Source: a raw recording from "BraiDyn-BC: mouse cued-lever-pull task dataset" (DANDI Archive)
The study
25 water-restricted, head-fixed mice learned over 15 sessions to pull a lever with the right forelimb within 1 s of a tone and hold it for water. The collection was made to relate cortex-wide activity to movement and to behavioural change during learning.

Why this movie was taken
It is a 59.4 s excerpt of one session, not chosen for its content. The awake male (VGluT1-Cre::Ai162, 109 days) expresses GCaMP6s in excitatory neurons; dorsal cortex is imaged through the intact skull, giving population calcium signals, not single cells. Olfactory bulbs top, visual cortex bottom, left hemisphere left. Left panel: blue-excited fluorescence, fixed contrast. Right panel: blue minus violet dF/F (less blood-flow signal, some remains on vessels), brighter = more active, relative to each pixel's 25th percentile in this clip, -5.5% to +18.8%. 199 frames, each averaging 9 raw frames (about 0.3 s), so faster events blur. No spatial scale; bleaching uncorrected. Tones (0.2 s) followed by successful pulls: 3.9, 20.1, 47.7 s; water: 4.3, 20.7, 48.1 s. Other pull bouts start at 10.4, 14.5, 23.1, 27.2, 31.7, 36.7, 39.2, 42.8, 52.6, 56.3 s, most with licking.

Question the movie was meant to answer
Does activity across dorsal cortex change around tones, lever pulls, licking and water, and if so where and when?

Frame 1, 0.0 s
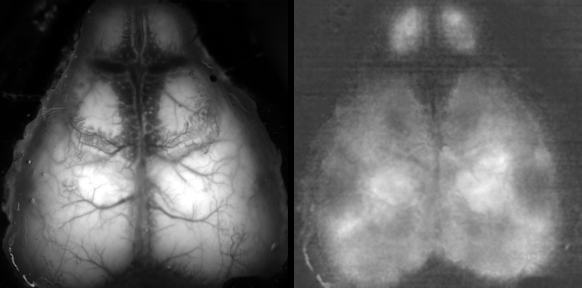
Excitatory neurons across the mouse's dorsal cortex are being read out as pooled calcium: spiking opens voltage-gated calcium channels, GCaMP6s binds the calcium that enters, and fluorescence rises within a few hundred milliseconds and decays more slowly. Each region's signal mixes somata, dendrites and axons, weighted toward superficial layers. From front to back lie the olfactory bulbs, the frontal motor areas, the limb and trunk somatosensory areas, and retrosplenial cortex along the midline with visual cortex beside and behind it. Haemoglobin makes the vessels dark in raw fluorescence, whose static brightness reflects expression and optics as well as activity.

A tone must be turned into a right forelimb pull, controlled mainly by left motor cortex, followed by licking and reward; the recording asks which areas join in, and when.

Almost four seconds before the first tone, the cortex is already active in patches. Both central parietal regions, probably limb and trunk somatosensory cortex, are elevated, more extensively on the right, as are the olfactory bulbs and posterolateral cortex, while medial frontal cortex is lower. This could reflect posture, spontaneous movement, sniffing or arousal, none of which is visible here. Uncorrected bleaching could also raise early values, though it would not readily explain this patchiness.

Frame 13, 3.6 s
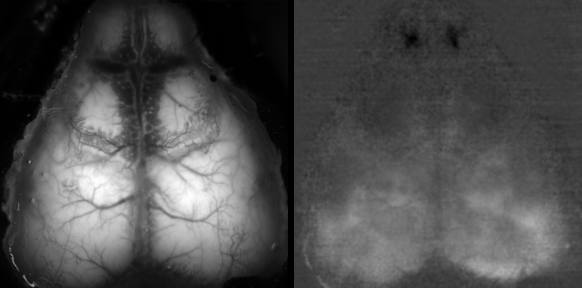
Excitatory populations in posterior cortex and the olfactory bulbs go through a surge outside the task and then quieten before any tone. Anterolateral frontal activity falls first, within about a second, while strips beside the midline stay relatively higher. The bulbs, right parietal cortex and right posterolateral visual or association cortex instead climb to a peak around 1.8–2.4 s, with the left hemisphere weaker. Almost everything then drops together by 3.6 s, leaving only modest posterior activity and bulb patches below their reference level.

A rise followed by a fall of about a second fits reduced firing as GCaMP6s signal decays, and rules out bleaching as the main cause. No lever or lick contact is logged here, but the load sensor averages 1.6 times the session mean over 0–2 s and 0.7 over 2–4 s, so body movement easing into stillness, with arousal or sniffing, is a likely driver. Vessel outlines sharpen at the peak, so residual blood-flow signal probably contributes, possibly also to the bulb undershoot. The first tone, at 3.9 s, will therefore arrive on a falling, fairly quiet background.

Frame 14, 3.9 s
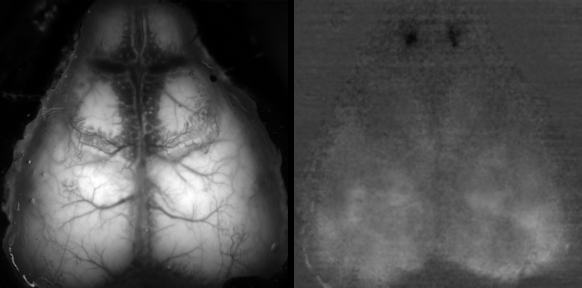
Excitatory activity in posterior cortex is still winding down as the tone arrives. Right posterolateral visual or association cortex and the right parietal patch dim further but keep their shape, as expected if firing has already dropped and calcium is clearing from the same populations, with GCaMP6s releasing it slowly. The left parietal patches hold steady or gain slightly, so the two hemispheres become more alike. The frontal areas lose a little of their earlier dip, but the change is too small to call recruitment, and the bulb patches stay below reference.

No region shows a clear tone response yet. This frame averages about 0.3 s around tone onset, and GCaMP6s needs time to rise, so the absence says little about whether the cortex has detected the sound. Auditory cortex also lies far laterally, at or beyond the edge of this view. The frame therefore serves best as a baseline for the coming pull.

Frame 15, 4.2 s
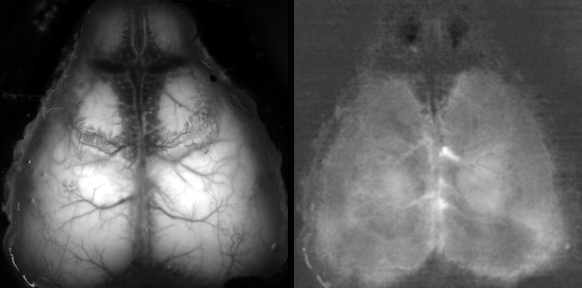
Excitatory neurons across both hemispheres are recruited together within about 0.3 s, as the mouse turns the tone into a successful pull. The lateral frontal motor areas, previously low, rise strongly, along with central parietal (probably limb and trunk somatosensory) cortex and strips beside the midline. Posterior cortex gains less, and the bulbs stay low, which argues against a uniform change in illumination.

A right forelimb pull should engage left motor cortex most, yet no clear left bias appears. Cortex-wide activation around movement is known from other mouse studies, probably reflecting arousal, posture and sensory feedback as well as the motor command. Tone, pull, early licking and perhaps water at 4.3 s fall too close together to separate here.

The brightest midline streaks follow vessels and the venous sinus. They are more likely residual blood or brain-motion signal than local firing, especially as activity-driven blood flow usually takes longer to develop.

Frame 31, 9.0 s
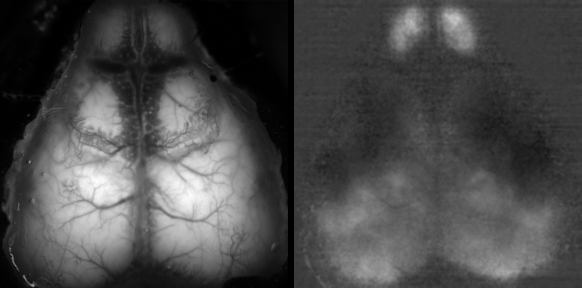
Activity narrows from the cortex-wide surge into limb and trunk somatosensory cortex, then jumps to visual cortex and the bulbs as the pull ends. The central parietal patches are strongest from 4.8 s, with the brightest focus briefly on the left until about 5.4 s. Lateral frontal motor areas also stay raised, but fade by 7.5 s. Right limb somatosensory cortex peaks again at 6.6–6.9 s, too late for GCaMP6s decay from one brief burst; the lever is still being pulled until 7.4 s and body movement is above average, so sensory feedback from pulling and posture probably keeps it firing.

Visual cortex behaves differently, falling by about a third to a half between 4.8 and 7.2 s before more than doubling within 0.6 s, as the bulbs climb to a peak at 7.8 s. This bulb–posterior map nearly repeats the pre-tone surge (spatial correlation 0.97), so it is probably a recurring state linked to body movement, sniffing or arousal rather than a reward signal. At 9.0 s the bulbs remain bright, posterior cortex has dropped, and lateral frontal and lateral somatosensory areas are below reference, though the parietal patches are not. Most midline streaks vanish by 5.1 s, favouring a brief motion or blood artefact.

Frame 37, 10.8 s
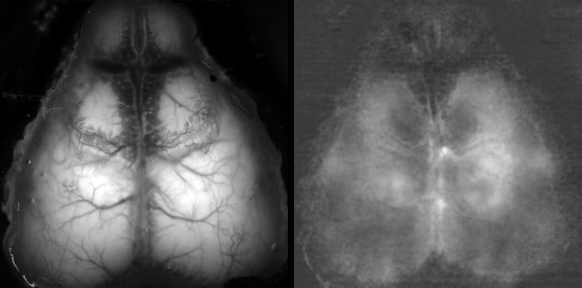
Excitatory populations across dorsal cortex surge again as the mouse licks from 10.2 s and starts an untoned pull at 10.4 s, so neither tone nor water is needed for this widespread activation. First, bulb and posterior activity drains away by about 9.9 s, while right lateral sensorimotor cortex sinks to its lowest level so far.

Around 10.2 s, central parietal, probably limb and trunk somatosensory, patches rise on both sides. Lateral frontal motor areas follow by 10.5 s, and right lateral sensorimotor cortex brightens strongly by 10.8 s. Medial frontal patches and the bulbs stay relatively low. Licking registers in the 10.2 s frame, before the lever does, so activity ahead of the listed pull is not evidence of preparation before movement.

The stronger right side is not what right-forelimb motor drive alone predicts; posture, left-limb or facial movement, or uneven optics could contribute. The midline streaks return along the same vessels as licking begins, strengthening the case for movement-linked blood or brain-motion signal.

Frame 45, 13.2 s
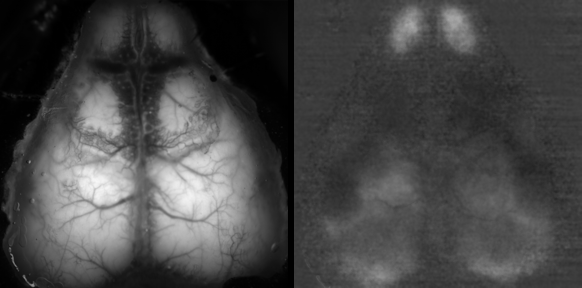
The surge around the untoned pull narrows into somatosensory cortex and the bulbs, with posterior cortex joining during the pull rather than after it. Right lateral sensorimotor cortex peaks near 11.1–11.4 s, while a compact left parietal patch, probably hindlimb or trunk somatosensory cortex, keeps climbing to about 11.7 s. Its raw fluorescence brightens too, so the patch is not just a product of the violet subtraction. This is a stronger left-sided focus than the brief one after the first pull, on the side opposite the pulling limb, but sensory feedback or a postural shift fits its position and delay better than a motor command.

Visual and posterolateral cortex peak at about the same time, 11.7–12.0 s, most strongly in left visual cortex, and then decline alongside the parietal patches, so this time there is no separate handover backward. Frontal areas fade first, reaching or falling below reference by 12.9–13.2 s, as expected if firing has dropped and calcium is clearing. The bulbs, up since 11.1 s, stay bright, so they have a separate drive, perhaps sniffing. No water was delivered, which weakens a reward account of posterior and bulb activity.

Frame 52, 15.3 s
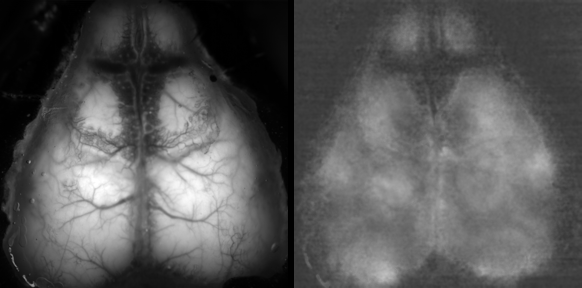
Excitatory populations across both hemispheres surge for a third time as the mouse starts another untoned pull at 14.5 s, again from a quiet cortex. By 13.8 s parietal and bulb activity has faded, leaving posterior visual patches and faint anterolateral strips that could reflect facial movement or preparation.

The venous sinus and its tributaries brighten by 14.4 s, peak at 14.7 s and mostly fade by 15.0 s, while the surrounding cortex keeps rising. This separation in time supports the view that the vessel signal is not local firing; it appears too early for activity-driven dilation, so brain motion or a venous pressure change is more likely.

Lateral frontal motor cortex, the left parietal patch and far-lateral patches on both sides, probably face or whisker somatosensory cortex, are strong by 15.0–15.3 s. Licking or whisking could drive the lateral patches. Left visual cortex is already raised at 14.4 s, so it does not simply follow the surge this time. The bulbs recover only by 15.3 s, again on their own schedule.

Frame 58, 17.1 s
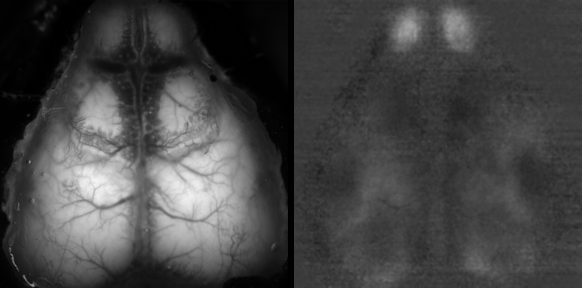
Excitatory activity around the third pull collapses back into somatosensory cortex and then fades, leaving the olfactory bulbs as the only strongly active region. The left parietal patch, probably hindlimb or trunk somatosensory cortex, peaks near 15.6–15.9 s, about a second after pull onset. It did the same after the previous untoned pull, which favours repeatable feedback or posture over chance. Lateral frontal motor cortex dims from 15.9 s, and the far-lateral patches fade to about reference by 17.1 s, as if face or whisker drive had stopped with licking, last logged at 15.7 s. Pockets just behind them, probably whisker cortex, slip slightly below reference on both sides, though residual blood signal could deepen that dip.

Visual cortex dims after 15.3 s, so the late posterior rise seen as the first rewarded pull ended is not obligatory. Instead, oblique bands behind and lateral to the parietal patches, probably posterior parietal or neighbouring association cortex, stand out at 15.9–16.5 s, most clearly on the right.

The bulbs brighten sharply by 15.9 s and dim only slightly by 17.1 s, again outlasting cortex without water, consistent with sniffing.

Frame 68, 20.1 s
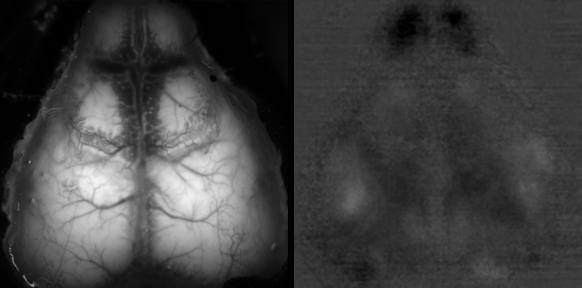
Excitatory cortex falls quiet after the third pull, then reorganises into a pattern unlike the pull surges. The bulbs drain from 17.1 s and sink well below reference by 19.2 s, while limb and trunk somatosensory cortex is dim by 17.7 s and stays low. Paired far-lateral patches, probably whisker (barrel) cortex, emerge by 18.6 s. Visual patches strengthen alongside them, and a bilateral retrosplenial and medial visual band joins by 19.2 s.

This band, absent at 18.6 s and mostly gone by 20.1 s, is a transient population event during stillness: no lever or lick contact is logged, and the load sensor reads only a tenth of its session average from 18 to 20 s. In other awake mice retrosplenial cortex shows the largest rise of the dorsal areas just before hippocampal ripples (PMC9876570), but whisking too slight to load the sensor, or an arousal shift, could also explain it. Posterior cortex peaks here with the bulbs suppressed, so the bulb–posterior pairing seen earlier is not fixed.

The second tone, at 20.1 s, finds limb cortex quiet and the lateral patches still active, most strongly on the left; their activity predates the sound.

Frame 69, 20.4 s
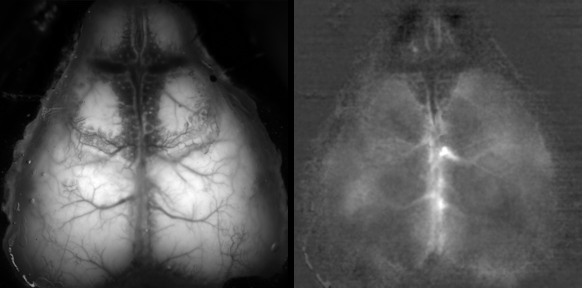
The tone sets off licking and a broad cortical response before the lever registers, and movement-linked vascular signal is again its brightest part. Licking is logged from 20.4 s but the pull and the water only at 20.7 s. The venous sinus and the veins joining it go from almost invisible to the brightest structures within one frame. Excitatory cortex gains more modestly: right lateral sensorimotor and limb cortex rise most clearly, with anterolateral frontal motor areas, while the left lateral patch that was active before the tone blends into a broader increase. Central parietal limb and trunk cortex rises by about as much, but from a lower start, and the bulbs stay below reference.

The vein brightens by about a fifth in raw fluorescence too, as expected if it briefly holds less light-absorbing blood. Large draining veins lose haemoglobin at locomotion onset in other awake mice (PMC11931294), so venous emptying is likelier than activity-driven dilation, which would darken them. Its spread probably contaminates the medial and retrosplenial brightening. Reward delivery cannot start this response, but tone and the movement it triggers remain inseparable. Left motor cortex shows no advantage, though GCaMP6s may still be rising.

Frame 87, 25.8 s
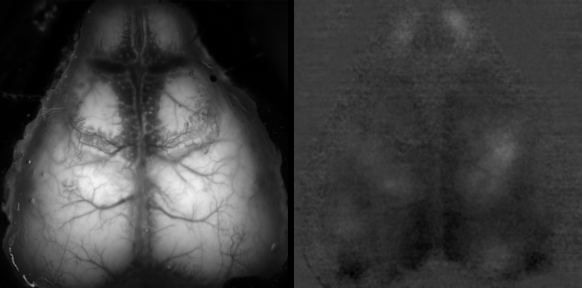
Excitatory activity settles into the somatosensory and lateral motor areas through the reward period and a further pull at 23.1 s, then collapses. By 21.3 s the vascular flash has largely gone, leaving lateral frontal motor cortex and the left parietal patch active. Sensorimotor cortex stays raised until 24.9 s, too long for GCaMP6s decay from one burst; licking is logged throughout from 20.4 to 24.4 s and body movement is high, so licking, posture and the second pull probably keep it firing.

The strongest focus moves to the right side by 23.1 s, and the right parietal patch peaks near 23.7 s. A left-sided focus is therefore not a fixed consequence of pulling; limb posture may decide the side.

Retrosplenial and medial visual cortex dim by 24.9 s while limb cortex stays high, reversing the balance at 19.2 s. The bulbs rise from 21.6 s, peak at 23.7 s with the second pull and rise again near 24.9 s as licking ends. By 25.8 s only weak right sensorimotor, left parietal and bulb activity remains; posterior cortex is mostly below reference, a dip that residual blood signal may deepen.

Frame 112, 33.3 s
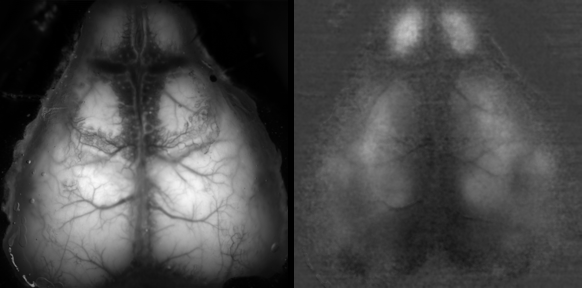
Excitatory cortex runs through two more untoned pull cycles, each starting from quiet. A second after the 27.2 s pull, frontal motor, limb and trunk somatosensory and far-lateral (probably face or whisker) areas are active almost symmetrically. By 29.4 s this has shrunk to faint lateral sensorimotor strips, and at 30.0 s a compact right parietal patch is the main remaining focus. By 30.9 s only faint paired frontal spots, far-lateral patches and right posterior visual cortex remain. The 31.7 s pull re-engages the same sensorimotor network, still active at 33.3 s. Venous streaks appear at 27.3 and 31.8 s, with the first licks and pulls, and are gone by 28.2 and 33.3 s, as expected if they mark only the first moments of movement.

The bulbs, probably through VGluT1-expressing mitral and tufted cells, are low before each pull and peak about 1.6 s after it. I earlier gave them their own schedule, but they now look loosely coupled to pulls, perhaps through sniffing or licking; residual blood signal could add to this lag. Retrosplenial cortex dips below reference late in both cycles, as it did from 24.9 s.

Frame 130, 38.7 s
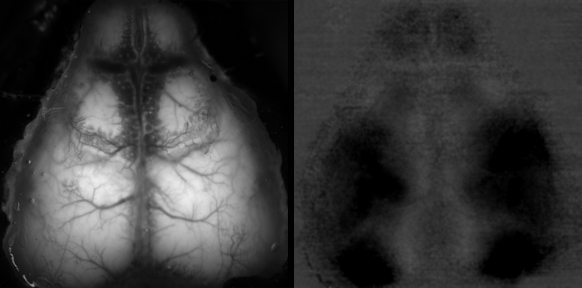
Sensory cortex switches between deep quiet and a brief sensorimotor surge. The 33.3 s activity collapses by 34.2 s, and by 36.0 s limb, trunk and far-lateral somatosensory areas and paired visual patches lie far below reference, some at the limit of the display. Retrosplenial cortex dips at 35.1 s but recovers by 35.4 s, so medial and sensory areas separate. Anterolateral frontal patches rise on both sides at 36.0–36.3 s, about half a second before the first lick (36.5 s) and the 36.7 s pull, and without a venous flash. Anterolateral motor cortex plans licking in other mouse tasks (PMC10620095), so this could be preparation, though unlogged facial movement is not excluded.

At 36.9 s sensorimotor cortex is active on both sides, with the strongest focus in the right parietal (probably hindlimb or trunk) patch. Only that patch remains by 37.8 s, when the bulbs are bright, about a second after the pull. At 38.7 s the trough returns, just before the next pull.

Its repetition, areal shape and rapid reversal favour reduced firing over bleaching; residual blood signal may deepen it. Faint venous streaks at 34.2 s accompany an isolated lick at 34.3 s, so they mark movement onset, not pulling alone.

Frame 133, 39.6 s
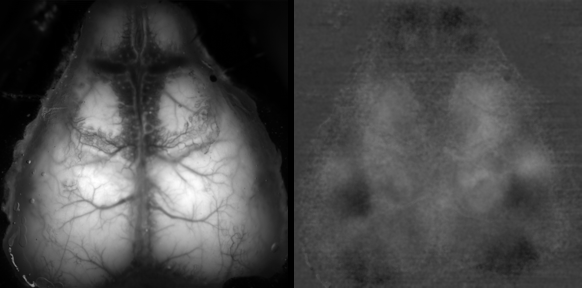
Excitatory populations climb out of a deep trough together as the mouse starts another untoned pull at 39.2 s and licks at 39.3 s. Until 39.0 s limb, trunk and lateral somatosensory cortex and the visual patches sink slightly further, reaching the bottom of the display in places, while the right anterolateral frontal area is less depressed, perhaps reflecting facial movement or preparation.

By 39.3 s frontal motor areas stand highest on both sides, and by 39.6 s activity extends back through sensorimotor cortex to the right parietal patch and a right far-lateral focus. Frontal prominence mostly reflects its shallower trough: sensorimotor and parietal cortex rise by as much or more in the same 0.6 s. Paired pockets lateral to the parietal patches, probably part of whisker cortex, and visual cortex are still near or below reference at 39.6 s, but they too have recovered by at least 4%, so they are released from the trough rather than held down. The bulbs stay low.

The sinus and veins flash at 39.3 s and almost vanish by 39.6 s, too briefly for ordinary activity-driven dilation, again favouring brain motion or venous pressure.

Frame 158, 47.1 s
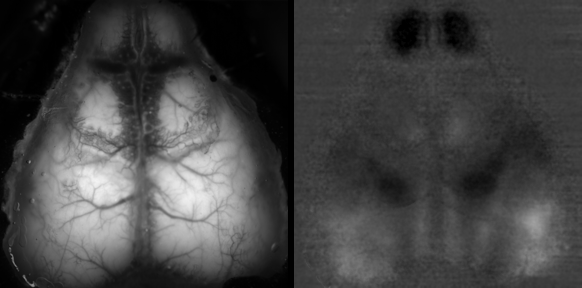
Excitatory activity swings from limb-dominated to vision-dominated across two untoned pulls. After the 39.2 s pull, the right parietal (probably hindlimb or trunk) patch is strongest at 40.5–40.8 s, while right visual cortex stays suppressed. By 42.0 s sensorimotor cortex has collapsed too. At 42.6 s, in the frame of the first lick, anterolateral frontal and lateral sensorimotor areas rise while the parietal patches do not, a true frontal-first start; the 42.8 s pull engages the rest almost symmetrically by 43.2 s, sparing pockets in probable whisker cortex.

Posterolateral and visual cortex then rise from 44.4 s and peak at 45.6 s, with paired medial frontal spots, probably secondary motor or cingulate cortex, as lateral frontal cortex falls. Lever and lick contacts have ended by 43.8 s, but the load sensor reads 1.8 times average from 44 to 46 s, and the map resembles the pre-tone surge (spatial correlation 0.78). Body movement outside the task, with orienting, eye movement or arousal, could recruit these areas; reward is not needed.

The bulbs peak 1.3 s after the first pull and 2.5 s after the second. By 47.1 s they and limb cortex are well below reference while posterior activity lingers and the mouse is nearly still. The third tone comes at 47.7 s.

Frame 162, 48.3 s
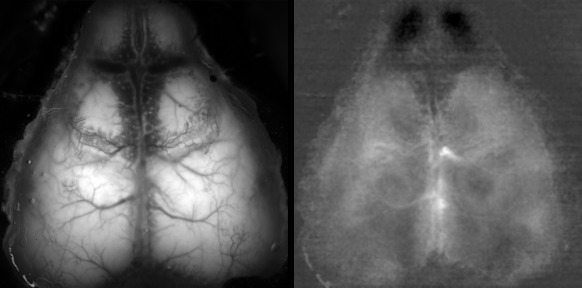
Excitatory cortex answers the third tone with another broad surge as the mouse licks and makes its rewarded pull, both logged at 48.1 s. Posterior activity largely fades by 47.7 s, and right visual cortex drops focally below reference; limb cortex and the bulbs lie lower than they did at the second tone, though posterolateral cortex is a little higher. The frame that begins with the tone shows no rise.

By 48.0 s the sinus and its veins flash, while frontal, medial and sensorimotor cortex rises modestly. By 48.3 s lateral frontal motor and lateral sensorimotor areas are strongly raised on both sides, with no clear left advantage. The central parietal patches, probably hindlimb or trunk cortex, remain dimmer than their surroundings, but they have gained about as much since 47.7 s as frontal cortex; their deep trough, not a delayed start, accounts for the difference. The bulbs remain suppressed.

The response begins with licking, pull and water together in the 48.0 s frame, so tone, movement and early reward cannot be separated. The vessel signal persists into 48.3 s and probably inflates midline and retrosplenial brightness.

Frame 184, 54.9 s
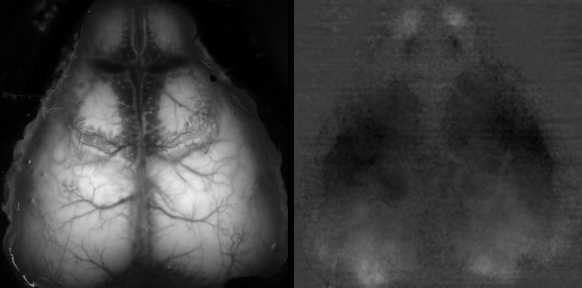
Excitatory activity shifts from frontal motor areas into limb and trunk somatosensory cortex after the rewarded pull, repeats this around the untoned pull at 52.6 s, then collapses. The parietal patches, already strong by 48.6 s, keep building as frontal cortex declines, and the right one dominates from 50.1 s to a peak at 50.7 s. The pull is over and licking stops at 50.3 s, but the load sensor stays at twice its average from 48 to 52 s, so posture or movement of other limbs explains this focus better than licking or the right-forelimb pull. The right patch dominates again at 53.7 s without water.

By 51.6 s frontal cortex has dimmed, while parietal patches and bands toward posterolateral visual or association cortex persist. Parietal activity lasting over three seconds after the tone needs continued firing, not just slow GCaMP6s decay.

The bulbs peak near 51.0 s, almost three seconds after the pull, and are back near reference by 52.8 s; the veins flash strongly at 52.5 s as the mouse resumes licking and pulls. By 54.9 s lateral sensorimotor cortex is far below reference on both sides, leaving weak visual and bulb activity; residual blood signal may deepen that trough.

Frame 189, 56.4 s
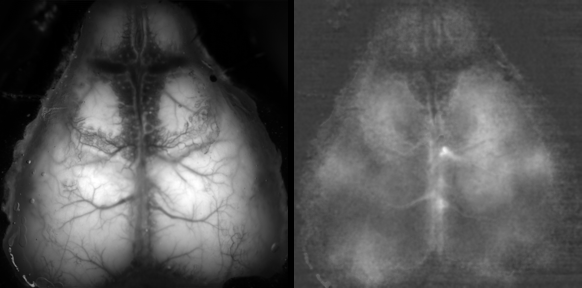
Excitatory populations switch on half a second before the listed 56.3 s pull, but together with licking, which is logged from 55.9 s. Until 55.5 s the trough deepens across lateral sensorimotor and limb or trunk somatosensory cortex, and visual cortex goes quiet, most strongly on the right. By 55.8 s both frontal areas are raised, while oblique somatosensory bands and the visual patches are still below reference.

The frontal areas, lateral sensorimotor cortex, probable whisker cortex and the right parietal patch all gain about 4–5% in that single frame; the frontal areas look first mainly because their trough was shallower. The sinus and veins flash in the same frame, as at other lick onsets, so movement had probably begun before the lever registered a pull, and this is not a clear case of preparation. The vessel signal stays strong through 56.4 s, perhaps because licking continues; it probably inflates midline brightness.

Visual cortex, mainly the left, starts to rise by 56.1 s. The right parietal patch passes 8% by 56.4 s, well ahead of the left, which truly lags at first; limb cortex again shows no left dominance.

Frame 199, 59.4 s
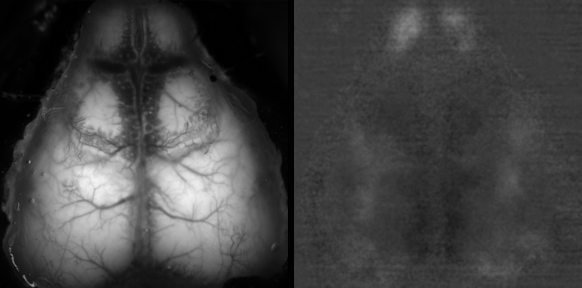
Excitatory activity around the last untoned pull shifts from frontal motor areas, strongest at 56.4 s, into limb and trunk somatosensory cortex, then shuts down. The right parietal patch peaks by 57.0–57.3 s, well above the left, as the vessel signal fades, again favouring posture or limb feedback over right-forelimb motor drive. Frontal and medial cortex drop sharply by 57.9 s, while both parietal patches outlast them to 58.8 s; pulling is logged until 58.4 s, so firing probably continues beyond slow GCaMP6s decay. Left visual cortex is bright by 57.0 s and right posterior cortex is relatively stronger by 57.9 s. At 59.4 s only faint lateral bands and fading bulbs remain, with retrosplenial cortex below reference.

The bulbs are already bright by 57.0 s, about 0.7 s after the pull, and peak at 57.3–57.6 s, so their lag varies from pull to pull; sniffing may set their timing.

Across the clip, surges accompany licking and pulls with or without water, bilaterally, and posterior surges also occur with body movement away from the lever (2.1 and 45.6 s). No separable tone or reward response emerges.

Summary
Excitatory neurons across the mouse's dorsal cortex work as a bilateral network that is recruited around movement and falls quiet in stillness. GCaMP6s reports their pooled firing with a lag, blurred further by 0.3 s averaging. Activity surges with rewarded pulls (4.2, 20.4 and 48.3 s) and untoned ones (for example 10.8, 15.0 and 56.1 s), usually in the frame of the first lick or pull. Frontal, lateral sensorimotor and parietal areas mostly start together; central parietal, probably hindlimb or trunk somatosensory, cortex often peaks later and outlasts frontal cortex, as expected of sensory feedback.

Body movement away from the lever recruits posterior cortex and the bulbs instead (2.1, 45.6 s). In stillness a retrosplenial–visual event appeared at 19.2 s, and between pulls sensory cortex sank into deep troughs near 36.0, 39.0 and 55.5 s. Brief venous flashes accompany most lick or pull onsets; brightening of the veins in raw fluorescence fits transient loss of venous blood, as reported at locomotion onset in other mice (PMC11931294).

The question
Partly answered. Activity clearly changes around licking and pulls, in both hemispheres, with frontal motor, lateral sensorimotor and limb somatosensory areas most involved (4.2, 10.8, 15.0, 48.3 s). Left motor cortex shows no consistent advantage despite the right-forelimb task. Similar surges without tone or water (10.8, 39.6 s) show that neither is required. In a day-1 recording of the same mouse, four tones that drew no lick or pull within a second changed mean cortical signal by under 1%, whereas tones followed by licking gave surges; this argues against a large response to sound alone, though that mouse was untrained. Three rewarded trials cannot exclude smaller tone or reward responses, and tone, licking, pull and water overlap too closely to separate. Activity at 20.4 and 55.8 s precedes the lever but coincides with licking; only the anterolateral frontal rise at 36.0 s clearly precedes both. One session cannot address learning.

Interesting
1. The olfactory bulbs are usually low before pulls and peak about 1–3 s after onset, with or without water, lagging sensorimotor cortex by 0.6–0.9 s here and by about 0.6 s in this mouse's next session. VGluT1-expressing mitral and tufted cells may follow sniffing. Fairly sure of the lag, less of its cause, as blood signal may contribute. Test: record nasal airflow and compare the violet channel.

2. The central parietal patch was stronger on the left around the first four pulls (for example 11.7, 15.6, 21.9 s) but on the right for all nine from 23.1 s (for example 40.5, 50.7, 57.0 s), the same side as the pulling limb. A change in bracing by the other limbs or trunk could explain the switch. Fairly sure it happens; the cause is a guess. Test: track all limbs on video, map the area by hindlimb stimulation, and swap the pulling limb.

3. Nearly the same bulb–posterior map returns at 2.1, 7.8 and 45.6 s (spatial correlations 0.74–0.97), without lever or lick contact at the time and in periods of above-average or recently high body movement. It may be a movement or arousal state separate from the task. Fairly sure of the pattern, unsure of its trigger. Test: combine whisker, pupil and body video with the load-sensor trace at full rate.

